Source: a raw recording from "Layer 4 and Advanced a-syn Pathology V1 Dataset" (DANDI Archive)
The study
Alpha-synuclein preformed fibrils, which seed Lewy-like aggregates, were injected into mouse primary visual cortex (V1), and neuronal calcium was imaged there in living mice, in layer 4 at 3-6 months after injection and in another mouse line at a later stage.

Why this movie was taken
It is one of many runs collected to follow V1 activity; nobody chose it for what it shows. It is a spontaneous activity run in live Scnn1a-Cre:GCaMP8s mouse 1101, 3 months after injection; the file does not say whether fibrils or control were given. Two-photon imaging of GCaMP8s, mainly in layer 4 excitatory neurons; it brightens when they fire and does not label aggregates. Left: fluorescence, fixed contrast. Right: same field, dF/F above each pixel's 30th percentile in this clip, black 0% to white +100%; fine speckle is noise, embossed edges are tissue motion. Excerpt of 600 of 3000 raw frames (10 Hz), 4 averaged per frame: 150 frames, 0-59.6 s, so fast events are blurred. Frames rigidly aligned and smoothed. Scale not recorded; orientation may be rotated or mirrored.

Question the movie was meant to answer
Which cells change in fluorescence during spontaneous activity, when, and how are these changes distributed over the field and in time?

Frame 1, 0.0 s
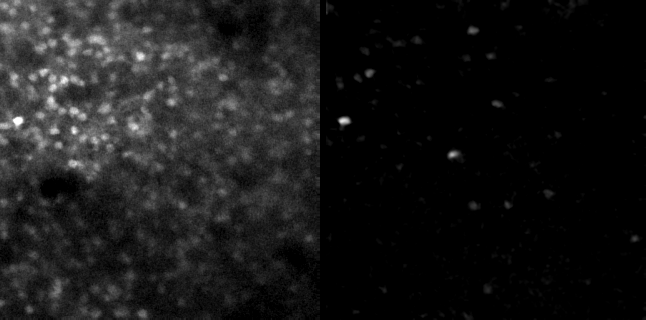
These are mainly layer 4 excitatory neurons of mouse V1, small, densely packed cells that take visual input from the thalamus and pass it to other layers, chiefly layer 2/3. When one spikes, calcium enters through voltage-gated channels, binds GCaMP8s and brightens the soma; as pumps and exchangers clear the calcium, the signal decays. With no stimulus being analysed, firing should reflect thalamic drive, recurrent excitation, local inhibition and arousal. The study asks whether seeded alpha-synuclein pathology alters this activity, but this animal's treatment is not given and aggregates are unlabelled, so the movie alone cannot settle that.

The network starts in a sparse state: of the many labelled somata, two stand out well above their own baseline, with about a dozen weaker ones scattered among silent neighbours. They may be firing now or still clearing calcium from spikes before the clip. Somata look brightest and most crowded in one region, yet dF/F is low in most of them, so resting brightness there probably reflects indicator expression, depth or optical access rather than current firing. The dark, cell-free gaps are probably blood vessels, which lack indicator and shadow the tissue beneath.

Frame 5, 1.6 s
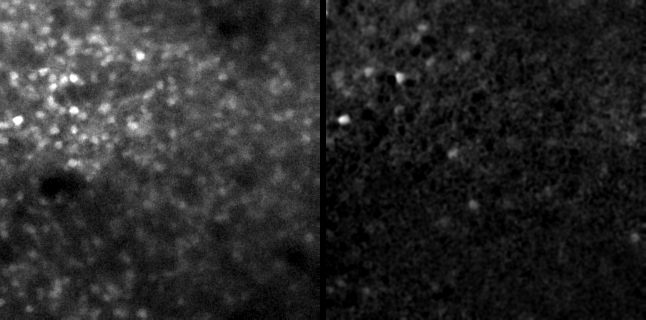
Activity stays sparse, but different neurons follow different time courses. One soma at the edge of the crowded region holds a strong GCaMP8s signal throughout, outlasting the decay expected from a single brief burst, so it is probably still spiking and re-supplying calcium as pumps remove it. The other initially prominent neuron fades gradually, as expected if its firing slows and clearance wins. Within the crowded region another soma emerges by 0.8 s and brightens further by 1.6 s, while most neighbours do not join it. The dark patch beside it is a resting-bright neighbour that is already dim at 0.0 s and stays so, so the rise is not that cell sliding sideways; real recruitment is the better reading.

The tissue between somata also brightens by about a tenth, while resting somata keep their fluorescence and so stand out as soma-sized dark holes. Calcium rising in labelled dendrites and axons around silent cell bodies would do this; a focus shift should have dimmed or blurred the somata. Several weak signals at 0.0 s had faded by 0.4 s, so some may have been noise or small position changes rather than firing.

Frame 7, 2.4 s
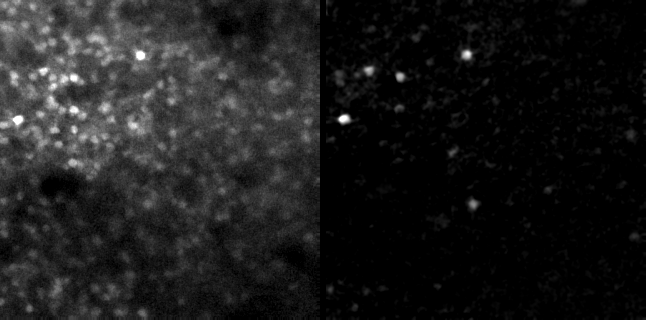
Another neuron joins the active set while overall activity stays sparse. At the far edge of the crowded region, a soma that was near its baseline at 1.6 s is bright by 2.0 s and still bright at 2.4 s. A rise within one 0.4 s step fits calcium entry during a burst, with the slower unbinding and clearance of calcium prolonging the signal. A second neuron inside the region strengthens over the same step, and an isolated one far outside it peaks at 2.0 s and then eases. They could share an input, but their neighbours stay quiet, so a few coincident bursts explain this equally well.

The diffuse signal between somata drops across the field while these cells stay bright. Resting somata do not sharpen as it falls, so calcium clearance from dendrites and axons fits better than a return of focus. The soma recruited at 0.8 s persists with a round outline, as a cell filled with calcium should. The sustained neuron remains strong after a small dip, as renewed spiking would produce.

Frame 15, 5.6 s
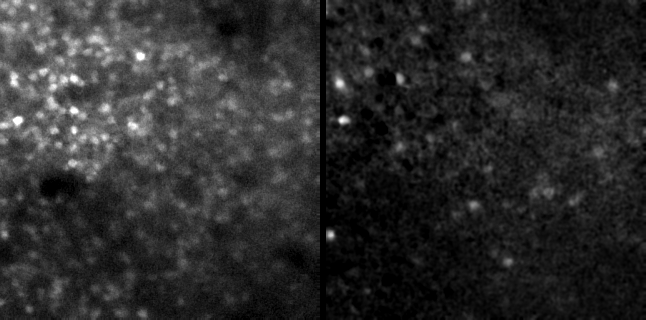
The active set turns over while the network stays sparse. The neuron at the far edge of the crowded region, bright at 2.4 s, declines over the next few seconds, and one inside the region dims by 4.4 s. In mouse brain jGCaMP8s falls by half in about 200 ms [PMC10060165], so these slow tails probably reflect continued firing at a falling rate. The sustained neuron stays strong.

Recruitment is staggered. One neuron far outside the crowd climbs from 2.8 s and is clear by 4.4 s. Another, near the sustained cell, and a distant one are clear by 5.2 s; the first brightens further by 5.6 s while the second eases. This scatter argues against a travelling wave.

Diffuse signal rises again from 4.4 s and is broadest at 5.6 s. Soma-sized dark holes return with it, but they are resting somata staying near baseline while the tissue around them brightens, and somata are no more blurred than before. Shared input to labelled dendrites and axons is therefore likelier than a focus shift. The soma recruited at 0.8 s remains active.

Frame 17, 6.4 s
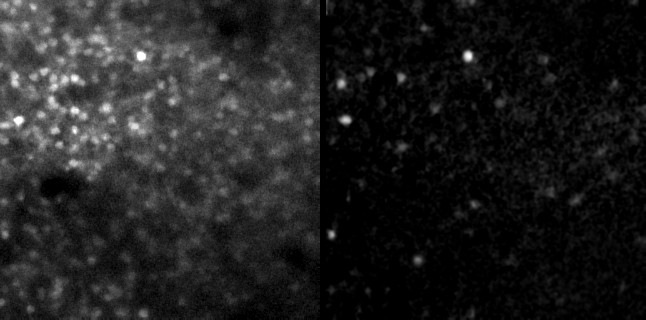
The neuron at the far edge of the crowded region fires again, probably the same cell that was bright at 2.4 s and then slowly declined. Its GCaMP8s signal climbs from weak at 5.6 s to strong at 6.0 s and stronger still at 6.4 s. A rise across two steps suggests a train of spikes adding calcium faster than it is cleared, and the cell brightens while the surrounding diffuse signal falls, so a focus change is an unlikely cause.

Far from the crowd, a quiet soma appears by 6.0 s and is already dimmer at 6.4 s, as expected from a brief burst. Another outlying cell fades almost to baseline over the same interval. The sustained neuron stays bright, while its neighbour recruited at 5.2 s weakens.

Diffuse signal subsides by 6.4 s, and most soma-sized dark holes fade with it because they were silent cell bodies set against brightened tissue. This favours calcium clearing from neurites over a returning focus. The soma recruited at 0.8 s is now weakening as its own bout runs down.

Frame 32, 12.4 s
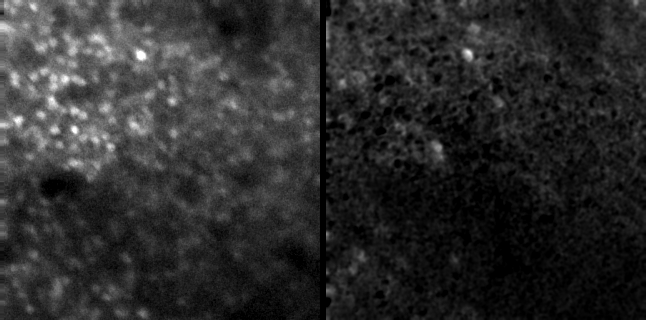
The active set turns over again, then the tissue moves. The two strongest neurons at 6.4 s both fade over the next 4-5 s, so the cell I called sustained had a long but finite bout; the decline probably reflects falling spike rates as clearance wins. Others take over one at a time: a soma above the crowd by 8.4 s, one inside it at 9.6 s, and another beyond its edge, weak until then, at 10.4 s. At 11.6 s a neuron at the crowd's lower edge, faint before, jumps to become the brightest in the field. Each fades afterwards, so firing remains staggered rather than synchronous.

At 12.4 s diffuse signal rises across the upper field, somata blur and lose about a tenth of their contrast, and the image edge turns ragged. Brain movement, perhaps from the mouse moving, explains the blur better than mass firing does, although arousal could add real neurite calcium; the many soma-sized dark holes are silent cells that stay near baseline within it. One of the two faded neurons brightens again from 12.0 s, just before the blur, so renewed spiking is likely, though displacement may distort its size.

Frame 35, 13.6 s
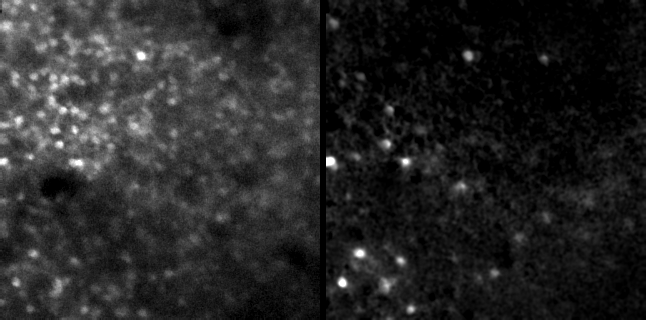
The network moves from staggered firing to its most clustered recruitment so far. At 12.8 s the lower field holds only weak signals, but by 13.2 s several neurons there and along the lower edge of the crowd brighten together, and most are stronger by 13.6 s. Diffuse signal falls over the upper field but rises around the recruited lower-field cells, as it would if their dendrites and local axons filled with calcium too. Compact somata that double in brightness point to spike trains, although somata across the field are still slightly blurred, so weaker cells remain uncertain. One outlying cell already dims by 13.6 s, as after a short burst.

Most neurons still do not join, so this is a partial ensemble. Shared thalamic or recurrent input could recruit it. Its timing just after the apparent brain movement suggests arousal, but no behaviour is shown.

The upper neuron that rebrightened peaks at 12.8 s and remains distinct, supporting renewed spiking. The soma at the crowd's lower edge, compact and bright at 11.6 s, fades as its own bout ends.

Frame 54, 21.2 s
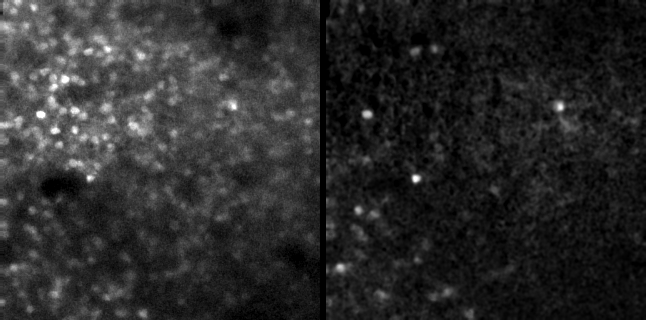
The clustered recruitment proves transient, and the network returns to staggered firing by different neurons. The lower-field somata end their bouts at different rates: some lose most of their signal by 14.4 s, while the strongest stay near peak until about 14.8 s, and all are weak by 16.0 s. A shared start therefore did not impose a shared duration. Two neurons inside the crowd, both faintly active from 13.2 s, climb later, peak around 14.8 s and fade by 17.6 s.

At 16.0 s diffuse signal nearly vanishes across the field while the strongest somata stay visible. This could be a lull in labelled dendrites and axons after the burst, but a small focus or light change could also do it and exaggerate the dimming; the blur that began at 12.4 s clears only by about this time.

By 17.6 s mostly different lower-field neurons are active, suggesting the earlier ensemble does not simply refire. A crowd neuron starts at about the same time and holds its signal to 21.2 s. A neuron beside the vessel-like gap is strong from 19.2 s and still bright at 21.2 s, probably still spiking. A distant outlier joins by 21.2 s. Diffuse signal has partly recovered, but most neurons remain silent.

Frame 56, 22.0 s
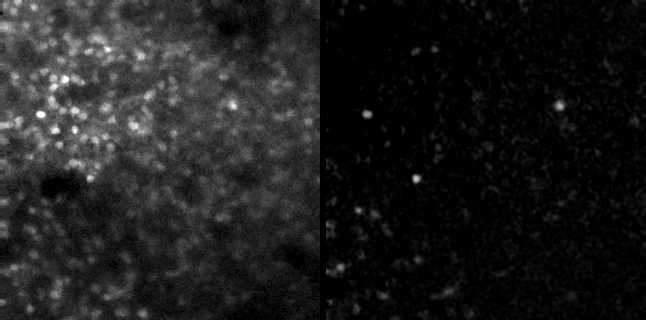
The network slips into another lull: no neuron is clearly recruited, and those active at 21.2 s persist or fade. The distant outlier stays strong at 21.6 s, then dims by 22.0 s, as expected if its burst slows and calcium clearance wins. The neuron beside the vessel-like gap and the crowd neuron remain distinct, so they are probably still spiking or slowly clearing calcium. Most lower-field neurons weaken together.

Diffuse signal falls stepwise across the field to almost nothing, much as at 16.0 s. A shared drop in input to labelled dendrites and axons could do this, but a small focus or light change could also lower everything and exaggerate the somatic dimming. A faint patch beside the outlier, perhaps neurites or an out-of-focus cell, fades before the soma does, so it may belong to this diffuse change rather than to the outlier's own firing.

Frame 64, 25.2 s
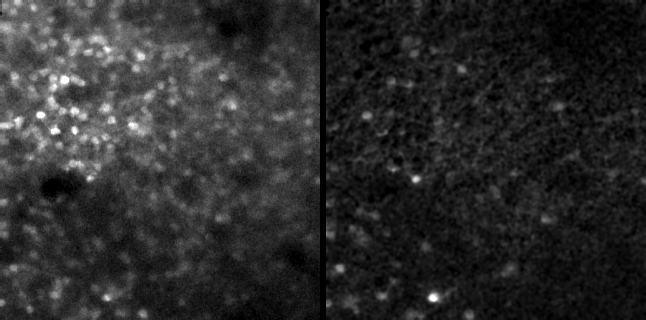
The network comes out of its lull by staggered recruitment again. After the quietest moment at 22.4 s, a pair of neurons at the upper part of the crowd and several lower-field cells brighten by 23.2 s as diffuse signal returns. Shared input could lift them together, though a focus or light change may contribute. The upper pair and two adjacent lower-field somata then dim by 24.8 s while diffuse signal persists, so their decline more likely reflects slowing spikes and calcium clearance.

Other neurons follow their own timing. One beyond the upper pair appears abruptly at 24.0 s and is much weaker by 24.8 s, as after a brief burst. A lower-field neuron, weak at 24.0 s, is the strongest in the field by 24.8 s and stays so at 25.2 s, consistent with a spike train. The neuron beside the vessel-like gap dims until 24.0 s, then rebrightens, probably from renewed firing, but embossed edges nearby show tissue motion that could contribute. The distant outlier keeps fading.

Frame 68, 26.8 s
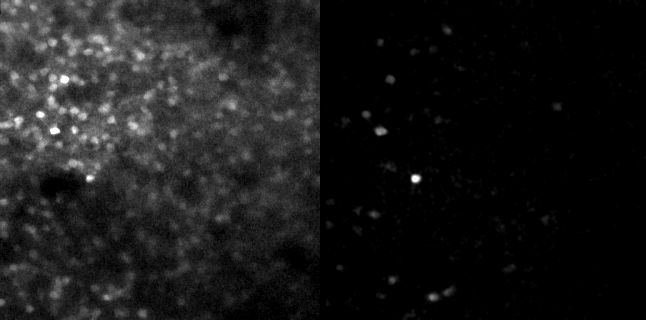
The neuron beside the vessel-like gap fires a new, stronger burst. Its GCaMP8s signal sags until 26.0 s, then jumps by 26.4 s and stays strong at 26.8 s. Its round outline and abrupt rise, as the embossed motion pattern subsides, point to calcium entry from a spike train, more convincingly than its earlier rebrightening did.

Two crowd neurons precede it. One, only a partial outline amid tissue motion at 25.6 s, is strong by 26.0 s and then declines step by step; the other is clear at 26.0 s, holds through 26.4 s and then halves. Thin processes seem to reach both somata at 26.0-26.4 s, possibly dendrites sharing the calcium rise. The lower-field neuron that led at 25.2 s dims over the interval, probably as spiking slows, and a smaller signal appears beside it by 26.4 s.

Diffuse signal collapses by 26.8 s, as in earlier lulls. The vessel-side neuron's persistence shows that somatic firing can outlast such drops, whether they reflect quieter neurites or a focus or light change.

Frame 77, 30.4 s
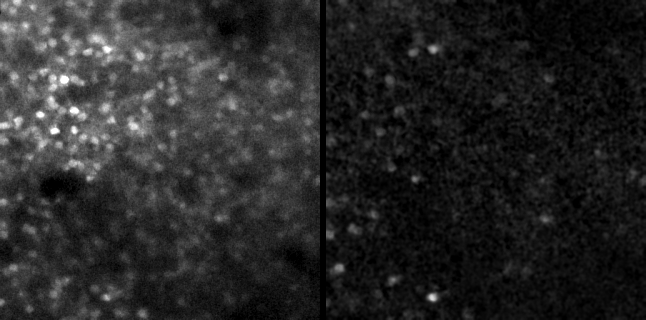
The network leaves its lull through another staggered handover. The vessel-side neuron's burst ends: its GCaMP8s signal falls from 27.2 s and is weak by 30.4 s. A decline over about 3 s probably combines calcium clearance with some continued firing at a lower rate. A bright crowd neuron near the gap fades slowly as well.

Others start at different times. A neuron at the upper edge of the crowd is faint at 27.2 s, clear at 28.0 s and nearly gone by 29.6 s, as after a short burst. The lower-field neuron, probably the one that led at 25.2 s, strengthens again from 28.0 s and is the strongest by 29.2 s. Its renewed rise while the vessel-side cell dims points to its own spike train. By 30.4 s an upper-crowd neuron is bright beside one already active, and a second lower-field cell joins.

Diffuse signal rises at 28.0 s, dips, then is broader at 30.4 s without obvious dark holes, so shared neurite activity or a focus or light change could explain it.

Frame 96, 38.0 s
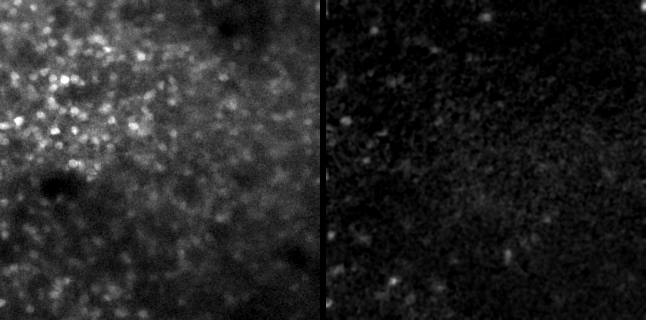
The network hands activity on to other neurons, with overlapping bouts of very different lengths. By 31.6 s a crowd neuron, an outlier and a lower-field neuron have joined the upper-crowd cell, while the former lower-field leader weakens. The outlier fades by 32.8 s, as after a short burst. The two crowd neurons stay active longer; the upper one dips at 32.8 s and jumps back to near its peak by 33.6 s, probably from renewed spiking, and both are weak by 38.0 s. Another lower-field cell is active at 34.4-35.6 s. The neuron that was sustained through the first 9 s of the clip becomes active again from 35.6 s, more weakly, so the same cell can enter repeated long bouts.

Diffuse signal now changes regionally: it nearly vanishes from the upper field at 32.8 s, favours the crowd at 35.6 s and the opposite side at 38.0 s. A uniform light change, which I had allowed earlier, cannot explain this alone; local neurite activity or tissue tilt could. Embossing at 36.8 s makes weak signals then doubtful. An elongated signal in the sparse lower field is about as wide as a soma, so it may be a cell with a stout dendrite or two overlapping cells.

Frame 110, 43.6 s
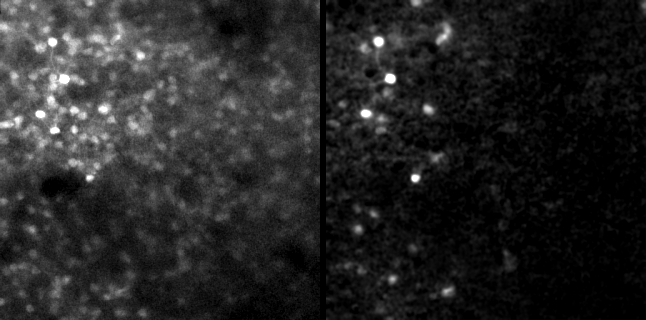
Activity in the network shifts from scattered single bouts to a clustered recruitment within the crowd. Until 41.6 s few neurons fire: a lower-field one flares at 38.8 s, an outlier above the elongated signal peaks near 40.0 s and fades, and an upper-crowd neuron stays bright through 41.6 s. At 42.0 s three crowd cells, a close neighbour of that neuron, one beside the vessel-like gap and one toward the sparse side, jump from near baseline to strong within one 0.4 s step. A fourth, already rising at 41.6 s, climbs to full strength by 42.8 s. Another follows at 43.2 s, and the sparse-side cell dims by 43.6 s, so the burst has a nearly common start, then late joiners.

Shared thalamic or recurrent input probably drives this. A thin process, probably a dendrite, hangs from the uppermost burst soma at 42.0 s and reaches toward the next by 42.4 s; it brightens while the upper cell is at full strength and the lower still rising, so it more likely belongs to the upper one. Embossing at 40.8-41.6 s precedes the burst, as brain movement preceded the 13.2 s ensemble. That repeats the hint of arousal, though behaviour is unseen. Diffuse signal rises inside the crowd but falls outside it, so local neurites probably join the burst.

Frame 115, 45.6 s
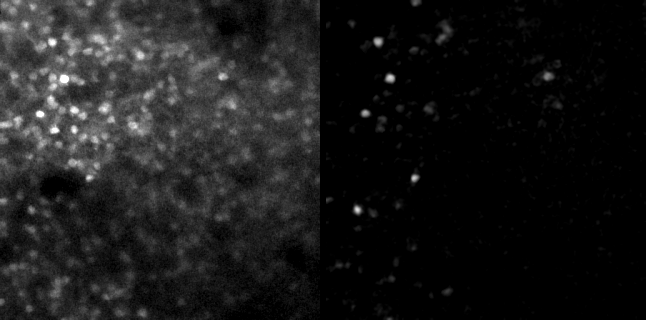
The clustered recruitment in the crowd winds down, and activity passes to neurons elsewhere. The four brightest crowd somata, including the one beside the vessel-like gap, dim gradually and nearly in parallel, yet all remain distinct at 45.6 s. This 2 s tail probably reflects spiking that tapers off and calcium being cleared after a large load. The thin process between the two uppermost cells is lost by 44.4 s, well before their somata. Thin dendrites clear calcium quickly because of their high surface-to-volume ratio, but a weak signal also sinks into the background sooner.

Meanwhile, a lower-field neuron near the gap climbs from 44.4 s to a peak at 45.2 s, against the general decline, so it probably fires its own burst as a close neighbour fades. A distant neuron beyond the crowd appears at 45.2 s amid faint local signal, perhaps from nearby neurites.

Diffuse signal almost vanishes by 45.6 s. A focus or light change could exaggerate the final dimming, but the somatic decline began earlier.

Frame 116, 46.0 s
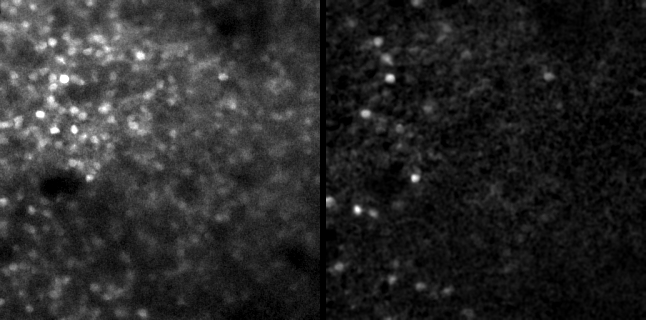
The crowd's burst keeps winding down unevenly while a few other neurons are recruited. The uppermost of the bright crowd somata dims further, as clearance wins, but the two below it hold, and the vessel-side neuron is as bright as before or slightly brighter. These cells are probably still spiking occasionally. The lower-field neuron that peaked at 45.2 s stays strong, a cell next to it brightens, and weak somata appear at the field edge and farther down.

Between the two uppermost crowd cells, a wedge-shaped signal appears in one step, tapering toward the lower soma. It lies where I saw a thin process earlier, so it may be a neuron with its proximal dendrite filling with calcium, though a slight focus shift could also expose it.

Diffuse signal returns abruptly and almost fieldwide, yet the distant neuron dims and the vessel-like gap stays dark. Shared neurite activity is possible, but such a broad, sudden rise also fits a focus or light change, making the weakest somatic gains uncertain.

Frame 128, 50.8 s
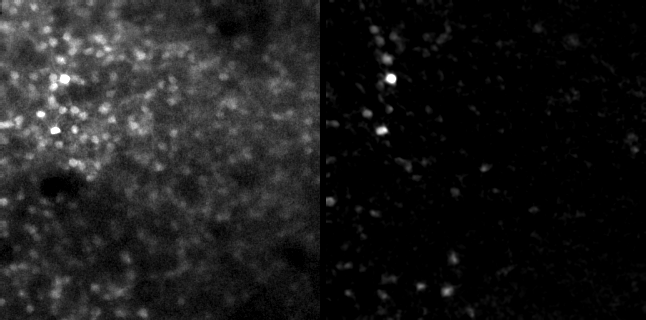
The crowd's old burst finishes as two neurons take over with strong spike trains. Most earlier participants fade by 48.4 s, but one soma midway down the crowd strengthens until 47.6-48.4 s before declining, so it was probably still firing. The vessel-side neuron dims steadily as clearance wins. At 49.2 s a neuron just below the midway cell is clear, then becomes intense by 50.0 s. The soma above, an earlier burst member, jumps alongside it after seconds of weaker signal. Both stay bright at 50.8 s as diffuse signal collapses, favouring calcium entry over displacement. The dark patch beside the upper cell is a silent neuron resting below the baseline set by its own earlier bouts, and it is lost to view only because the tissue around it darkens.

A thin process, probably a dendrite, spans the midway and newly active somata at 49.2-50.0 s, without showing that they are connected. Near the gap, a brief elongated signal could be neurites or tissue shift. The wedge seen at 46.0 s became rounder, faded and returned, making a soma likelier. Outside the crowd, one lower-field neuron is strong at 47.2-47.6 s, and four others, quiet until 48.8 s, jump together by 49.6 s as the crowd pair rises; several bursts may simply have coincided.

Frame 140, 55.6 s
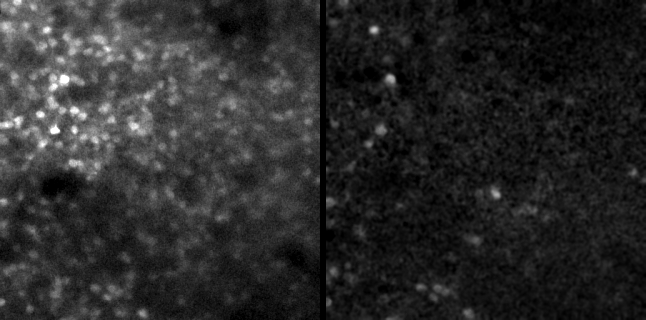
The two leading crowd neurons end their bouts at different rates as other cells take over. Both remain intense to 52.4 s; the lower then fades clearly by 54.0 s, while the upper holds longer and weakens mainly after 54.0 s. The dF/F display saturates, so their decline may begin earlier than it looks. These multi-second tails suggest falling spike rates as well as clearance, and the separate timing suggests that a shared onset did not impose a shared duration.

A third neuron, near the top of the crowd, brightens by 51.6 s and stays active. An outlier at the far side peaks around 53.2 s and dims, while a neuron beyond the crowd emerges then and strengthens to 55.6 s. A small soma beside the lower leader appears by 54.8 s. Most lower-field cells weaken.

Diffuse signal rises first on the sparse side at 52.4 s, then fieldwide by 55.6 s with soma-sized dark holes in the upper crowd. These holes stay near their own baseline while the tissue around them brightens, and resting somata elsewhere remain sharp, so neurite activity around silent cells fits better than a focus shift.

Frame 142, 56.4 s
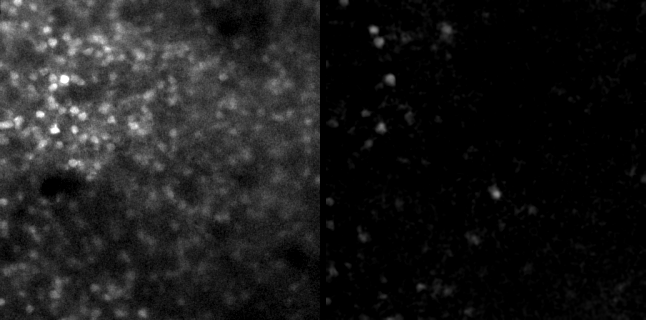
The network recruits another neuron at the top of the crowd as fieldwide signal drops away. Right beside the cell active there since about 51.6 s, a soma that was near baseline at 55.6 s is clear by 56.0 s and just as distinct at 56.4 s. It lies where one of the strongest members of the 42.0 s burst was, so it is probably that cell firing again. Its compact outline brightens while the surrounding signal falls, so calcium entry during a burst is likelier than a focus change. The two cells may share input, but their onsets are seconds apart. A fuzzier signal at the crowd's upper edge also grows, perhaps a slightly out-of-focus soma with its dendrites.

The neuron beyond the crowd stays strong, probably still spiking, while the larger crowd soma eases and most lower-field cells weaken.

The diffuse signal collapses by 56.4 s, and the soma-sized dark holes go with it because the bright tissue that outlined those silent cells is gone. Resting somata do not sharpen as this happens, so falling neurite calcium is likelier than a returning focus. Weaker cells sit on that diffuse signal, so their loss need not mean they stopped firing.

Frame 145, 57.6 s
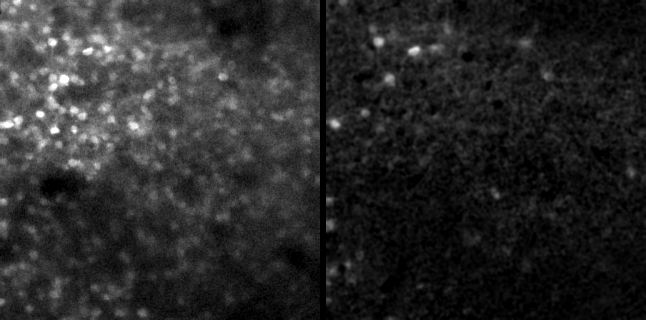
The network recruits two crowd neurons abruptly after a second of mostly fading activity. One near the crowd's top is almost at baseline at 57.2 s but among the brightest by 57.6 s, and it also stands out in raw fluorescence. A rise within 0.4 s fits calcium entry during a burst. A soma at the field edge, faint at 57.2 s, strengthens over the same step. They may share input, but most neighbours do not join.

Older bouts end separately: the neuron beyond the crowd dims from 56.4 s, as clearance overtakes slowing spikes, and a mid-crowd cell fades into the background. One of the top pair weakens while its partner and the larger crowd soma persist, probably still spiking.

Diffuse signal returns fieldwide at 57.6 s, strongest over the upper field, with soma-sized dark holes where silent somata stay near baseline. Somata are not blurred, so shared neurite activity is more likely than a focus shift. The two strong somata rise well above it, but weak new signals on the sparse side could belong to this diffuse rise rather than to somatic firing.

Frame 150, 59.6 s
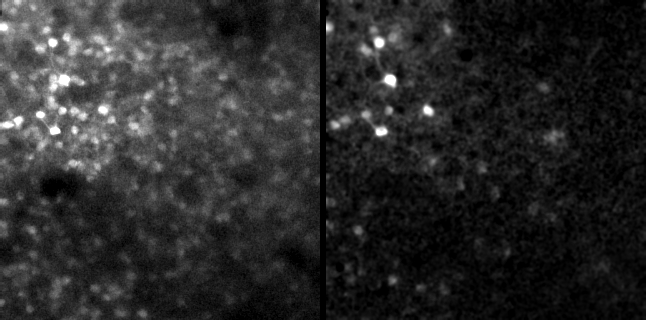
The network ends the clip with a clustered but stepwise recruitment inside the crowd. The abrupt recruit of 57.6 s is nearly gone by 58.8 s, so its burst was brief, while one of the top pair strengthens by 58.0 s and stays intense, probably still spiking. A mid-crowd neuron jumps at 58.0 s and fades from 58.8 s. After a lull in diffuse signal at 58.8 s, a neuron toward the sparse side appears within one step at 59.2 s, and the larger crowd soma and one below the mid-crowd cell become intense by 59.6 s. Most of these cells also took part in the 42.0 s burst, so shared input to a recurring group could drive them; most neighbours stay weak.

Thin processes, probably dendrites, show at 59.6 s. The lower one appears as the lower soma fires, not when the mid-crowd cell peaked, so it more likely belongs to the lower soma. The upper one is already detectable at 58.0 s, when the top-pair soma surges and before the larger soma does, so it probably belongs to the top soma, as at 42.0 s. Diffuse signal and a few dark holes return, mostly silent somata against brightened tissue; these compact, intense somata favour real calcium entry.

